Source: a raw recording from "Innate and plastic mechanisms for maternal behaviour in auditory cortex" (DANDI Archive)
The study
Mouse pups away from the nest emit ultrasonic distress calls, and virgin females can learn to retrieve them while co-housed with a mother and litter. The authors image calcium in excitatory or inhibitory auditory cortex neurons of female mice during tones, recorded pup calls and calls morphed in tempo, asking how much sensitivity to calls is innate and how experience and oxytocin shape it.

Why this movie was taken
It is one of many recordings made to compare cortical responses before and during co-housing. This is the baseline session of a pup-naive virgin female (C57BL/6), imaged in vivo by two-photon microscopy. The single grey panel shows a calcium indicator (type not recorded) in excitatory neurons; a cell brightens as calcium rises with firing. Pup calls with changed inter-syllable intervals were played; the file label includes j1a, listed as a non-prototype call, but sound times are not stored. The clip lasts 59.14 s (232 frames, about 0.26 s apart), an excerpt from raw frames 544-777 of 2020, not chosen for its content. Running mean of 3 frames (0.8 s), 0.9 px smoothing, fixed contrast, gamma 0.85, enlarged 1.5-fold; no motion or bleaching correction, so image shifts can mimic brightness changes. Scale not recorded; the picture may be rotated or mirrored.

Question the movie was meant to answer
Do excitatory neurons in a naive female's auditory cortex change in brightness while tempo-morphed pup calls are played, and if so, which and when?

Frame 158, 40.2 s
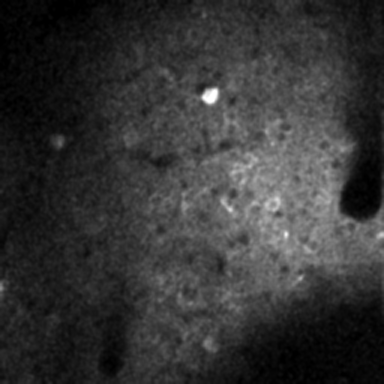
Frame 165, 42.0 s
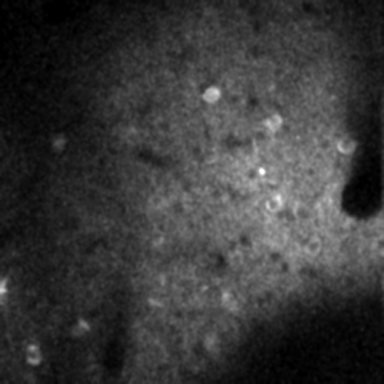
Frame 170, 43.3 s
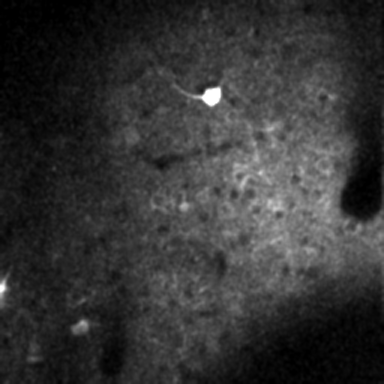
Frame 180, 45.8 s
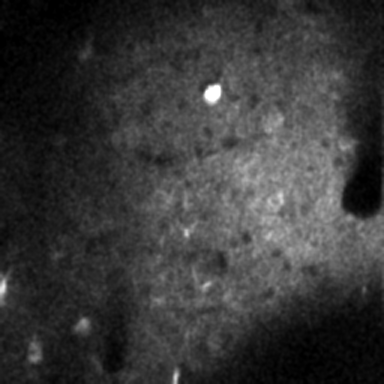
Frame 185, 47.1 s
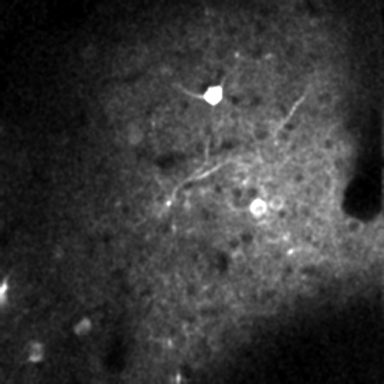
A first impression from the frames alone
One neuron switches from brief bursts to a several-second high-calcium plateau. The neuron burst near 5 s and cleared within about two seconds, stayed quiet for about 32 s, burst again at 37.6-38.1 s, then rose at 43.0 s and stayed at or near the display limit until about 49 s, with a slow fall only after 52.5 s. The same cell cleared quickly earlier, so fixed slow buffering is a poor explanation. Sustained or repeated spiking, a long dendritic plateau, or a change in excitability after the 38 s burst are inferences. The display limit hides the plateau's internal structure, and depth shifts overlap part of it.

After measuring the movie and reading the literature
Apparent calcium plateau contains at least two bursts
One neuron that seemed to switch into a seconds-long high-calcium state shows two separate flashes about 3.6 s apart inside that period, which a clipped display hides, and in a second recording the same cell made its long event before a short one.

Three limits come first. The raw unclipped trace and sound times are missing, so the shape of the soma peak and its trigger cannot be tested. The simple version of my account, two bursts summing with one fixed shape, does not fully fit. And this is one cell seen in two clips.

The long event is real: the soma stays at the display limit for 5.6 s from 43.3 s, against 0.3 s and 1.3 s for the events at 5 and 38 s. It is not a smooth plateau. The curved neurite flashes above 6 SD three times in the clip, and two of those flashes, at 43.8 and 47.4 s, lie inside it. The ring around the soma falls to 950 at 46.3 s and climbs to 1,741 at 47.1 s.

Depth drift is the main threat, since resting soma brightness follows it (correlation 0.85). I therefore compared frames at the same depth coordinate. At 0.13-0.14 the neurite was lit at 5.4 and 46.8 s but dark at 45.1 s, although the ring was about as bright at 45.1 as at 46.8 s. Depth alone does not explain the gap. The dips at 44.3 and 49.4-50.2 s remain contaminated.

Using the 38 s event as a template, one late burst explains 51% of ring variance and two explain 80%. Two still fall short between the bursts (862 predicted, 1,092 seen) and at 50-53 s (285, 404). Slower clearance of bigger bursts or weak extra firing would each fill that shortfall. I also withdrew a supporting measure: clearance times after the last and the 38 s flash match at one brightness level but not at others.

In rec_15980919 the same cell has a long event first (9.0 s) and a short one later (2.3 s), against a one-way switch. There the neurite was near baseline by 25.3 s while the soma stayed clipped until 26.4 s. Its second ring rise has only a sub-threshold neurite rise.

Could the processing create this? There is no projection. Fixed contrast does create the flat top. The three-frame mean blurs 0.8 s and tends to merge flashes, so it cannot split one flash into two 3.6 s apart. The 59 s excerpt makes 'brief bursts, then a plateau' look like a sequence from very few events.

Spiking, and the reason the soma lags, are inferred. The source paper could not be opened. The nearest paper opened, PMC8060029, already covers summed multi-spike signals; nothing general is left as new.

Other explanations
1) Weak continued firing between the two bursts, hence sustained soma activity (about 17%): supported by the ring at 1,200-1,450 at 44.8-45.8 s and the template shortfall; against it, the neurite is dark at matched depth. Clipping prevents a decision.
2) Dendritic plateau across the whole long event (about 3%): the one measurable neurite goes dark; other dendrites are out of plane.
3) Lasting change in excitability after 38 s (about 3%): long-then-short order in rec_15980919 (n=1 pair) argues against; recording order is unknown and two clips are few.
4) One burst with slow decay (about 1%): second flash and 51% fit argue against.
5) Motion or focus alone (about 1%): explains dips, but resting core rarely exceeds about 3,100 at sampled depths.
Cell damage or indicator overfilling could coexist with any of these; the cell returns to baseline, otherwise untested. Population locking: other spots' onsets at its events were 4, 1, 2, 15 (mean 7.1, 95th percentile 22.8) here, and 9, 14, 8, 8 (mean 7.4, 95th percentile 15.0) in rec_15980919, so none exceeded chance. Sound locking: not testable.

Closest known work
Nearest opened: PMC8060029 (passages), simultaneous spikes and GCaMP6 in layer 2/3 visual cortex. Same: fluorescence grows with the number of spikes in an event; it also shows a neuron with abrupt, sustained fluorescence and spiking, then loss of spiking, excluded as possibly damaged. Differs: our cell recovers, no electrode, display clipped, indicator unknown.
PMC7459331 (opened, passages): sparse sound-evoked high-rate bursting cells in trained auditory cortex, 2/1314 in naive mice with Cal-520. Same: rare very bright cell; differs: sound timing unknown here, so their criterion cannot be applied.
PMC8387235 (opened, passages): same research topic; auditory-cortex GCaMP6s fibre photometry in co-housed virgins, no single-cell event durations.
PMC6974354 (abstract in search only, not opened): coupled soma and dendrite signals in layer 5.
Left as new: nothing general; only the description of this one cell.

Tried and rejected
First registration failed on a library argument, rerun in a check. Exponential fits gave time constants of 0.6-3.0 s, confounded by depth and poor fits. Deconvolution also placed a peak at about 45.6 s in the ring, and adding a burst at 44.3 s improves the template fit only from 80% to 84%; neither is claimed because depth changes there. A small neurite bump at 48.6 s (242) is below threshold. The 6-SD detector misses the 5.6 s flash, so absence of detection is weak evidence. My earlier 'same 1.5 s unclipping delay' was withdrawn as proof because it depends on criterion. The event census is not depth-corrected. rec_15980931 shows a different-looking plane; cell not matched. Unclipped raw trace and electrode recording: not possible here.

